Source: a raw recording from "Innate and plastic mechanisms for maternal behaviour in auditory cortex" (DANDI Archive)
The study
Isolated mouse pups emit ultrasonic distress calls, and virgin females can learn to retrieve them while co-housed with a mother and litter. The authors imaged excitatory or inhibitory neurons in female auditory cortex while playing pure tones, recorded pup calls or calls morphed in tempo.

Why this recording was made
It is one of many, taken at baseline, first retrieval and 24 h later. Virgin female NV41 (C57BL/6) was co-housed, tested for retrieval every 12 h, and imaged here when she had just begun to retrieve. Prototypical calls (most common interval between syllables) and non-prototypical calls were played; the session label lists j1a, j8a and j3a, of which j8a is prototypical. Sound times are not stored. One grey panel: two-photon imaging in vivo of a calcium indicator (type not recorded) in inhibitory neurons, brighter as calcium rises with firing. The clip lasts 58.62 s, about 0.26 s per frame, from raw frames 931-1164 of 1220. A 5-frame running mean (1.3 s) and slight smoothing blur fast events; fine flickering grain is photon noise. Contrast is fixed; motion and bleaching are uncorrected; scale is not recorded. The clip was not chosen for its content and may be uneventful.

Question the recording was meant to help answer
How do inhibitory neurons in auditory cortex respond to different pup calls at this stage of maternal experience?

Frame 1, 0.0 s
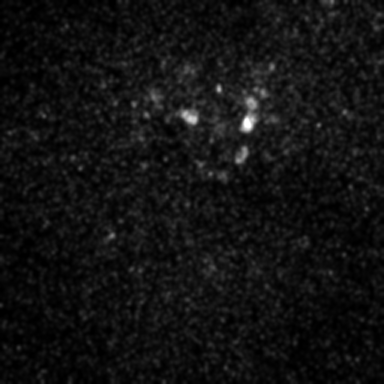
The inhibitory interneurons of this female's auditory cortex release GABA onto nearby excitatory cells and onto each other, setting how strongly and how precisely in time the circuit answers sound. Each spike opens voltage-gated calcium channels, and the indicator reports the resulting calcium rise, typically over hundreds of milliseconds to seconds, so it follows bouts of firing rather than single spikes. Pup calls reach these cells through thalamic and local cortical input. The experiment asks which interneurons respond to calls of prototypical and altered tempo now that she has just begun to retrieve.

Only a few cells stand out from the dark neuropil, as expected if the indicator is confined to interneurons, a minority of cortical neurons. Three somata form a column, with a fainter neighbour beside the upper one, and a bright clump lies across from the column. Photon noise is strong enough to print a dim centre or a lobe on a cell this faint, so no indicator-free nucleus, and nothing about the cells' health, can be read from one frame. The brightest cell could be firing or simply express more indicator; its centre reaches the top of the display range, where a further calcium rise would not show. Small spots nearby are probably processes or cells cut at their edge. This frame therefore serves as a reference; only later changes can reveal activity.

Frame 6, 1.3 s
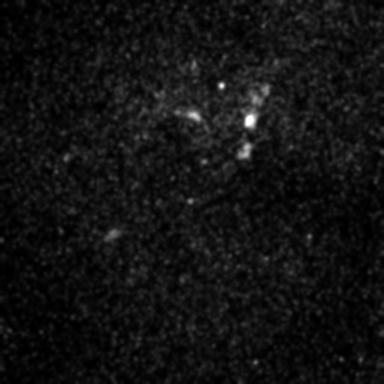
The cortex itself most likely moved, so these interneurons are being cut at a slightly different depth, and no firing can be read with confidence. The whole group shifts together by about 0.3 of a soma width, and signals change in opposite directions at once. The clump, the upper column cell and a faint patch beyond the lower column cell lose signal, while the lower column cell, the small spot between the clump and the column, and a distant soma gain it. A shared sound response should not dim some interneurons exactly as the tissue slides, whereas a new focal plane would do both. If she was awake, a change of posture could have done it, since in awake mice the cortex can move axially by several micrometres (PMC7318612); single breaths would be too quick to survive the averaging.

A calcium rise in one of the brightening structures remains possible. The clump looks thinner and the lower cell lumpier, but photon noise alone reshapes cells this faint, so outlines add little. The brightest cell stays bright throughout, with no distinct transient, although its centre is too bright for the display to show a further rise.

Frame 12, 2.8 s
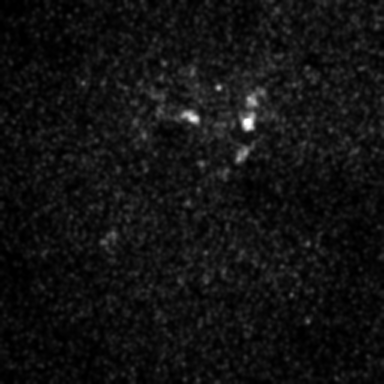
The cortex settles back, and the interneurons return to nearly the signal they had at the start, which supports displacement rather than firing as the cause of the recent changes. The column, the clump, the small spot and the distant soma all slide the same way by roughly a quarter of a soma width, ending close to their first positions.

The clump and the upper column cell recover as the small spot and the distant soma dim, so gains and losses both reverse with the tissue. The upper cell was weakest near 1.8 s, while the tissue was still displaced. Calcium entering with spikes would have no reason to follow the slide in both directions. The clump now looks broader and the lower column cell narrower, but cells this dim change outline by as much from photon noise alone, so neither says where the plane cuts them. The brightest cell shows no clear transient, and no shared response to sound can be made out.

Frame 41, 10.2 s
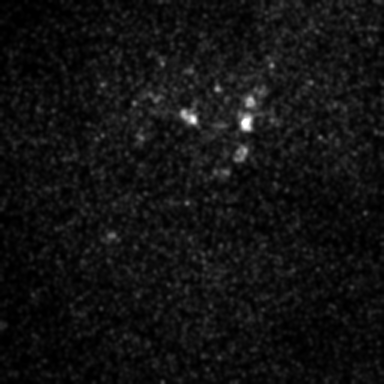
These interneurons show no clear calcium response, shared or single, over these seven seconds. The tissue is steadier than before, with joint shifts of little more than a tenth of a soma width, so a strong bout of firing in any cell should have stood out. None does: the clump dips slightly near 6 s and recovers, and the upper column cell wavers, but both stay close to what photon noise alone produces.

The rings and lobes that come and go in the clump and the lower column cell are likewise no larger than noise would print on an unchanging soma, so they show neither activity nor a change of depth. The brightest cell stays bright throughout; since its signal never falls away like a transient, strong expression or a high, steady calcium level explains it better than a response to one call. Brief or sparse spiking could still be hidden, because the averaging spreads it over more than a second and some interneurons raise little calcium per spike.

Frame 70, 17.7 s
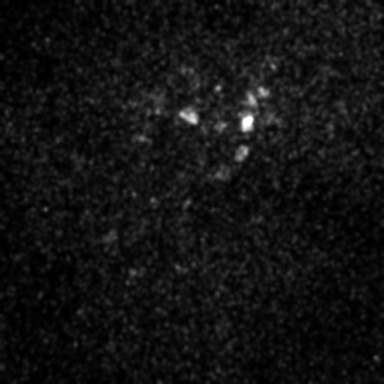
One interneuron, the faint neighbour beside the upper column cell, is probably starting to fire. Its signal stays low for about five seconds, then climbs from about 15 s and has nearly doubled by the end. The rise is confined to this cell: the upper column cell, only about a soma away, holds its level, as do the lower column cell and the clump. The tissue has meanwhile moved by less than a tenth of a soma width from its average position. A change of depth should have disturbed the nearby somata too, so calcium entry during a bout of spikes is the likelier cause. A peak followed by slower decay at the same place would support this.

The small changes of outline in the upper cell, the clump and the lower cell are no larger than photon noise would make them, and the distant soma is too dim for its apparent fading to mean anything. The brightest cell holds its level, again without a transient. No response is shared across the group.

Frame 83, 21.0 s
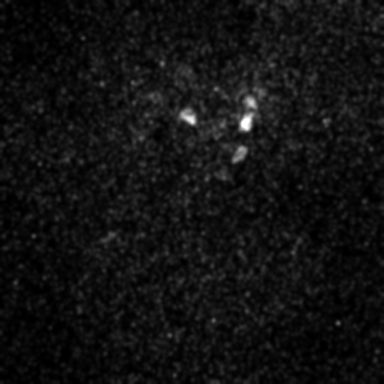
The neighbour of the upper column cell completes what is most probably a bout of firing. Its signal peaks near 18.4 s at nearly three times its resting level, falls by half within about a second and is back near rest by the end. Rapid calcium entry during spikes, then clearance by pumps and buffers, would give this rise and fall, with the averaging blunting the peak.

The tissue hardly moves through the peak and the first half of the decay, by well under a tenth of a soma width, and the brightening stays within one compact soma. The upper column cell, the lower column cell and the clump keep their signal within photon noise, so they show neither a compensating loss, as a change of depth might cause, nor the opposite response that inhibition between the two neighbours might give. Only toward the end does the group slide together by about a tenth of a soma, and the small spot dims then, probably by losing focus. The brightest cell shows no clear transient. Without sound times the bout could be driven by a call or arise spontaneously.

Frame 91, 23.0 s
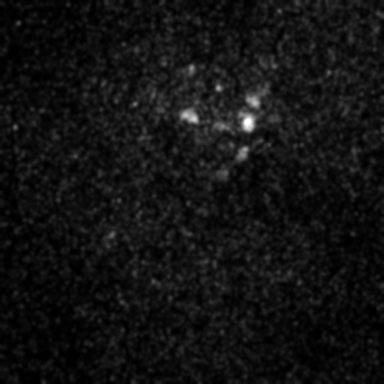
The cortex slides again, by about a sixth of a soma width, while a possible new signal appears in one interneuron. In the last half second a diffuse patch between the clump and the brightest cell rises to roughly one and a half times its usual level. This could be the first part of a firing bout or a weak cell entering the plane; it is too early to tell them apart.

The established somata do not settle the matter. The lower column cell loses some signal and then partly recovers, and the clump and upper cell vary only as much as photon noise would make them, so there is no consistent loss to show that the plane has left these cells. The small spot returns within the first second and then persists, so its earlier fading was probably a loss of focus. A compact profile beyond the clump and a faint strand near the lower cell are at the limit of the grain. The brightest cell stays bright without a clear transient, and no shared calcium rise appears.

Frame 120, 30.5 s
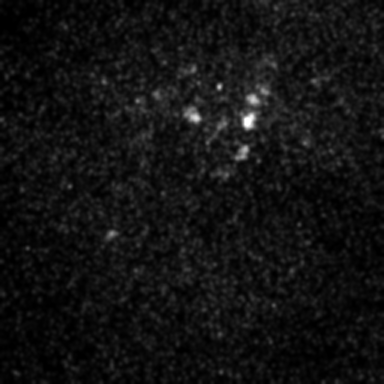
The interneuron between the clump and the brightest cell fires in a clear bout. Its signal climbs within about 1.3 s to a peak near 24.3 s, roughly four times its resting level, falls by half in a little over a second and reaches rest by about 27.5 s, as expected of calcium entry followed by slower clearance. The tissue moves by only a few hundredths of a soma width during the rise, and the clump, the upper column cell and the lower column cell change far less. The patch contracts to a compact spot as it fades, perhaps because dimmer parts of the cell sink into the noise first.

A second structure beyond the outer side of the clump brightens about a second later. It is a branched process or small cell that roughly doubles near 25.3 s and is gone about a second later. It could be a dendrite receiving input or a part of another neuron; the tissue was drifting slowly by then, so refocusing is also possible. A larger joint slide of the group comes only near 29 s, after both signals have gone. Thin strands seen at the end are too faint to trust. Without sound times neither event can be tied to a call, and no response is shared by the whole group.

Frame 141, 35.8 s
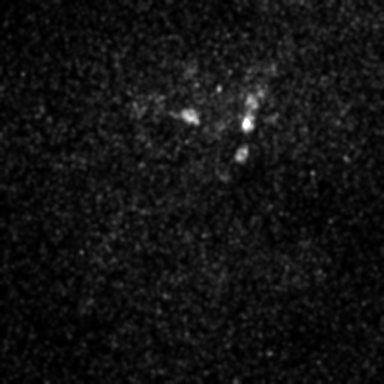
Four interneurons brighten together for about a second near 35.2 s, but the tissue slides at the same time, so refocusing and shared input cannot be separated. The lower column cell changes most: it gains signal from about 34 s, reaches roughly one and a half times its usual level and has begun to fall by the end. The upper cell's neighbour rises by a little over half, and the clump and upper cell by about a quarter, all within about 0.3 s of each other. Common excitatory drive could do this, for example from a call.

Against that, the group shifts by about a sixth of a soma width while they brighten, and the distant soma, the small spot and the cell between the clump and the brightest cell do not rise with them. A plane cutting four somata more squarely would look the same, and the very similar timing fits a single movement well. The lower cell's dim-centred outline at the end may show its nucleus, though noise can do that in a cell this faint. The cell between the clump and the brightest cell shows no new bout, and the short process suggested at the clump's outer side is not distinct from the grain.

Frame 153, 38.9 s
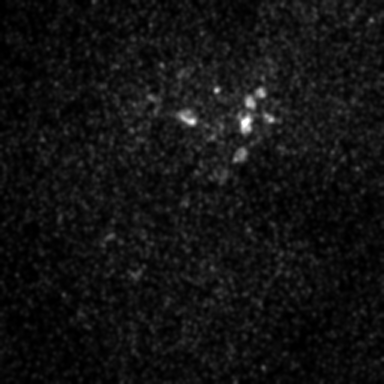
Two sites near the column brighten one after the other, and firing is likely in at least the second. A cell or process just outside the brightest cell builds from about 36.5 s to about three times its usual level by the end. Repeated spiking could load it with calcium over these two seconds, but the tissue slides slowly in one direction over the same period, by about a seventh of a soma width, so it may instead be coming into the plane. In the last half second the upper cell's neighbour doubles its signal. Its first bout came with the tissue almost still, and a second rise in the same soma fits renewed firing.

The clump, the upper cell and the lower column cell keep their signal close to photon noise, so nothing shows that the plane now grazes them, and the upper cell does not weaken as its neighbour rises. The cell between the clump and the brightest cell nearly doubles for about a second around 37 s, then fades; a few spikes or brief refocusing would fit. The brightest cell stays bright, and no response is shared across the group.

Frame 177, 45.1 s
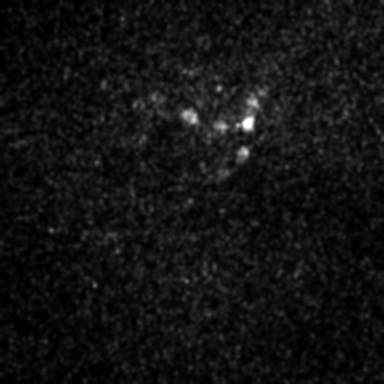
The upper cell's neighbour fires in the clearest bout of this interval. Its signal peaks near 39.7 s at about three times its resting level, falls by half over the next two seconds and is back at rest by about 43.5 s. The fast rise and slower fall are what calcium entry and clearance would give, and the tissue moves by only a few hundredths of a soma width during the fall. A similar bout occurred in the same soma near 18 s, while visits of the tissue to this lateral position at 11 and 21 s left it dim, so firing explains it better than refocusing. The upper cell itself gains about 40 per cent around 40.2 s; it may share input with its neighbour, although a slight change of depth could add signal to both.

The site outside the brightest cell loses most of its signal within about a second as the tissue shifts slightly, as abruptly as the averaging allows, so refocusing remains plausible there. The cell between the clump and the brightest cell flickers weakly near 42.5 s, then brightens in the last second to more than twice its usual level. A small spot beside the brightest cell lights at the same time while the group slides, so its second bout is not yet secure. The clump and the lower column cell stay close to noise.

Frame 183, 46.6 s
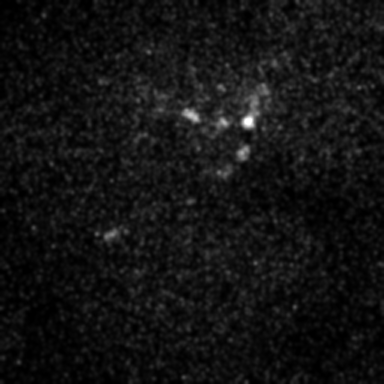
The interneuron between the clump and the brightest cell probably goes through a second, smaller bout of firing while the cortex slides to a new depth. Its signal peaks near 46.1 s at about three times its resting level, in the same place as the first bout, and weakens only modestly by the end. The tissue has passed this lateral position several times without the cell lighting up so strongly, which favours calcium entry, though depth can differ at one lateral position.

The distant soma climbs from barely visible to about twice its usual signal within roughly a second. A short burst could do this, but the group moves by about a seventh of a soma width at the same time, the upper cell loses over a third of its signal, the clump weakens, and the patch beyond the lower column cell gains. Such opposite changes fit a shift in depth, as in the first two seconds, when the distant soma also brightened as the upper cell and clump dimmed. Refocusing is therefore the likelier reading for the distant soma. The spot beside the brightest cell vanishes within half a second. No shared response appears.

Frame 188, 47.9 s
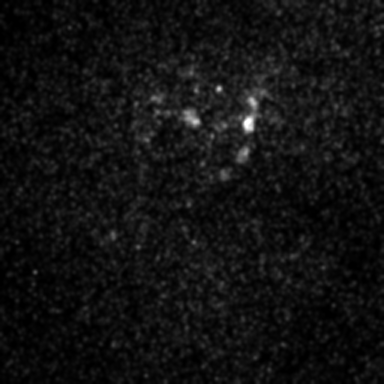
The interneuron between the clump and the brightest cell returns to rest as the cortex moves back, so calcium clearance and refocusing overlap here. Its signal halves about a second after its peak near 46.1 s, close to the half-decay of its first, larger bout, and reaches rest by about 47.6 s. Clearance from a smaller load would give this, although the last part of the fall coincides with a slide of the group by about a sixth of a soma width and may be steepened by it.

The distant soma fades over the same second or so and is left as a faint remnant. The upper cell regains its normal signal meanwhile, and the clump dips to about two thirds of its usual level near 47 s before partly recovering. The distant soma and the upper cell thus reverse together with the tissue, so displacement explains the distant soma better than firing. The changing outlines of the clump and the brightest cell are within what photon noise produces. The brightest cell stays bright, and nothing suggests a shared response.

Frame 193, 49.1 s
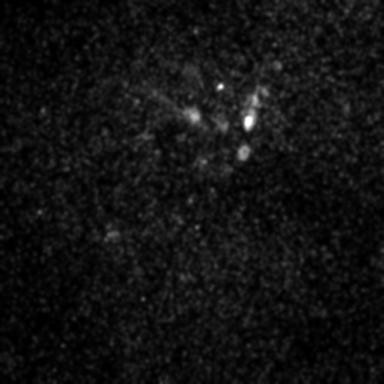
The plane has probably returned to a depth first visited near 1.3 s, where it cuts these interneurons through different parts. The group slides by about a fifth of a soma width, back toward its position then, and the same combination of changes recurs: the small spot brightens strongly, to about 1.7 times its usual level, the lower column cell gains a little, and the clump and the patch beyond the lower cell lose signal. That repeat of both position and pattern is better explained by displaced tissue than by renewed firing.

In the last half second a faint strand extends outward from the clump for about two soma widths. It may be a dendrite lying nearly in the plane, but it barely exceeds the grain, so I hold this loosely. The lower cell's dim centre at this depth may be its nucleus, with the same reservation. The cell between the clump and the brightest cell regains only a weak, diffuse signal, too small to count as a bout. The brightest cell shows no transient, and no shared response appears.

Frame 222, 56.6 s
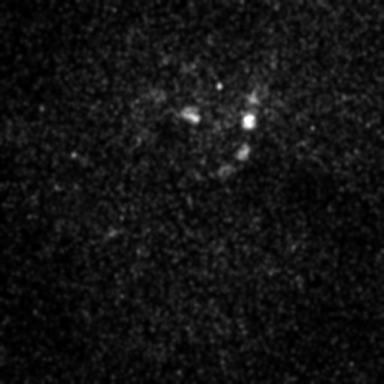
The interneurons show no clear firing bout over these seven seconds, and the tissue holds steadier, moving by about a tenth of a soma width. The clump and the small spot return to their usual signal within about two seconds, and the faint strand at the clump is gone within about 1.3 s, all consistent with the plane leaving the depth it had just visited. After that the clump, the upper column cell and the lower column cell vary only about as much as photon noise would make them.

The cell between the clump and the brightest cell lights weakly once more near 50.7 s, then fades and shows no further bout. The best new candidate is the patch beyond the lower column cell, probably a weakly labelled soma: it stays faint and variable, then strengthens in the last second or so. Modest firing is possible, but it is near the noise and shows no decay yet. The brightest cell remains steadily bright. This quiet stretch suggests that the larger single-cell rises seen earlier are not simply what noise produces at these sites.

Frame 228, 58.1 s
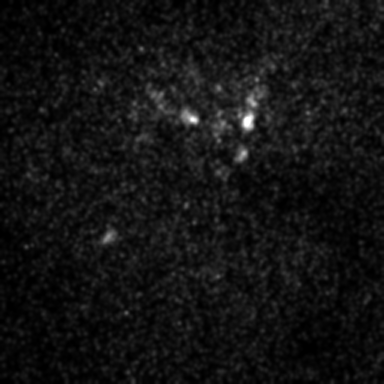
The distant soma brightens strongly and may be firing, although the cortex is moving again. Its signal rises mainly after about 57.1 s and reaches two and a half times its usual level by the end, more than at any earlier time. When it brightened near 1.3 and 46.6 s, the upper cell and the clump lost signal with the change of depth. This time both stay near their usual level, as does the lower column cell, so refocusing is a weaker explanation than before. The group does slide by about an eighth of a soma width as the soma rises, so movement could still contribute.

A weak, diffuse signal returns between the clump and the brightest cell near 57.9 s, spread more widely than in that cell's bouts and far smaller, and a faint profile beyond the clump's outer side strengthens slightly at about the same time. These could reflect shared input, but both are close to the noise. The patch beyond the lower column cell falls back within about a second, and the small spot fades. The brightest cell stays bright, and no response shared across the whole group can be identified.

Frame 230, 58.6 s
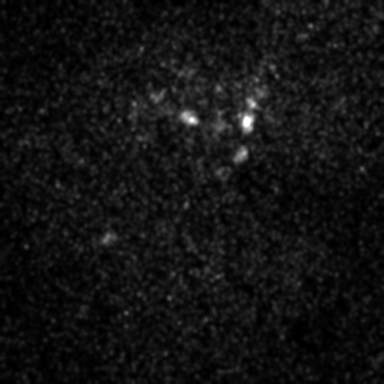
The distant soma's calcium signal falls as the clip ends, losing about a third of its peak within half a second. Clearance after a short burst could begin this way, and no established soma brightens or dims with it beyond noise. The group is still sliding slightly, however, and the fall is cut off too early to follow, so firing is plausible but not secure. The diffuse signal between the clump and the brightest cell also weakens, but it was never far above the noise.

The thin remnant beyond the clump and the shape of the patch beyond the lower column cell are too faint to interpret. The brightest cell stays bright. Three bouts remain the best evidence of firing in this clip: two in the upper cell's neighbour, near 18 and 40 s, and one in the cell between the clump and the brightest cell, near 24 s. They fall in different cells at different times, and with sound times missing none can be tied to a call.

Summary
Inhibitory interneurons in auditory cortex release GABA onto excitatory cells and onto each other, shaping the strength and timing of responses to sound. Spikes let calcium in through voltage-gated channels, so the indicator reports bouts of firing. Over 58.6 s, about six labelled cells stayed recognisable. Single cells brightened one at a time, with no calcium rise shared by the whole group.

Three bouts stand out. The faint neighbour of the upper column cell rose to about three times its resting level near 18.4 s and again near 39.7 s, falling by half in one and two seconds. The cell between the clump and the brightest cell rose about fourfold near 24.3 s and fell by half in a little over a second, with a smaller, less certain bout near 46 s. Nearby somata changed much less, and the tissue was nearly still around these first three peaks, so firing is likelier than refocusing. A site outside the brightest cell (38.9 s) and the distant soma (58.1 s) are weaker candidates because the cortex was sliding.

Tissue movement is real but smaller than it looks: joint shifts reach about 0.3 of a soma width. Opposite gains and losses near 1.3, 46.6 and 49 s fit a changed depth. Most changes of outline, such as rings and lobes, are what photon noise would print on static cells. The brightest cell stayed bright throughout, with its centre at the display limit.

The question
This movie does not answer the question. Sound times are missing, so no calcium change can be assigned to the prototypical call (j8a), to j1a or j3a, or even to sound. Without baseline or 24 h clips, the effect of maternal experience cannot be judged either. The bouts near 18, 24 and 40 s show that at least two interneurons probably fired separately from the others. Four cells brightened slightly together near 35.2 s, which could be shared input, but the tissue was sliding. The missing strong shared response does not prove silence: averaging, noise and movement could hide brief or weak responses, and calls may have been few in this clip.

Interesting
1. The upper cell's neighbour and the cell between the clump and the brightest cell probably fire in separate, intermittent bouts from a low resting signal. Confidence is moderate to good for the bouts at 18, 24 and 40 s, and low for the smaller events. If the bouts are sound-driven, the two cells may prefer different calls. Sound times, a calcium-independent marker and repeated presentations would test this.

2. The brightest cell stayed bright, with no clear transient. Strong expression is likeliest; sustained firing or high resting calcium from poor cell health is possible. Its centre is clipped in the display, so added activity there could be missed. Unclipped data, a second marker for expression and targeted electrical recording would separate these.

3. A branched structure beyond the clump's outer side roughly doubled near 25.3 s, a second after the neighbouring interneuron's bout. It may be a dendrite or part of another neuron, lit by its own input or brought into the plane by slow drift. Confidence that it brightened is moderate; its identity and link to the clump are unknown. A depth stack and staining for interneuron types would help.

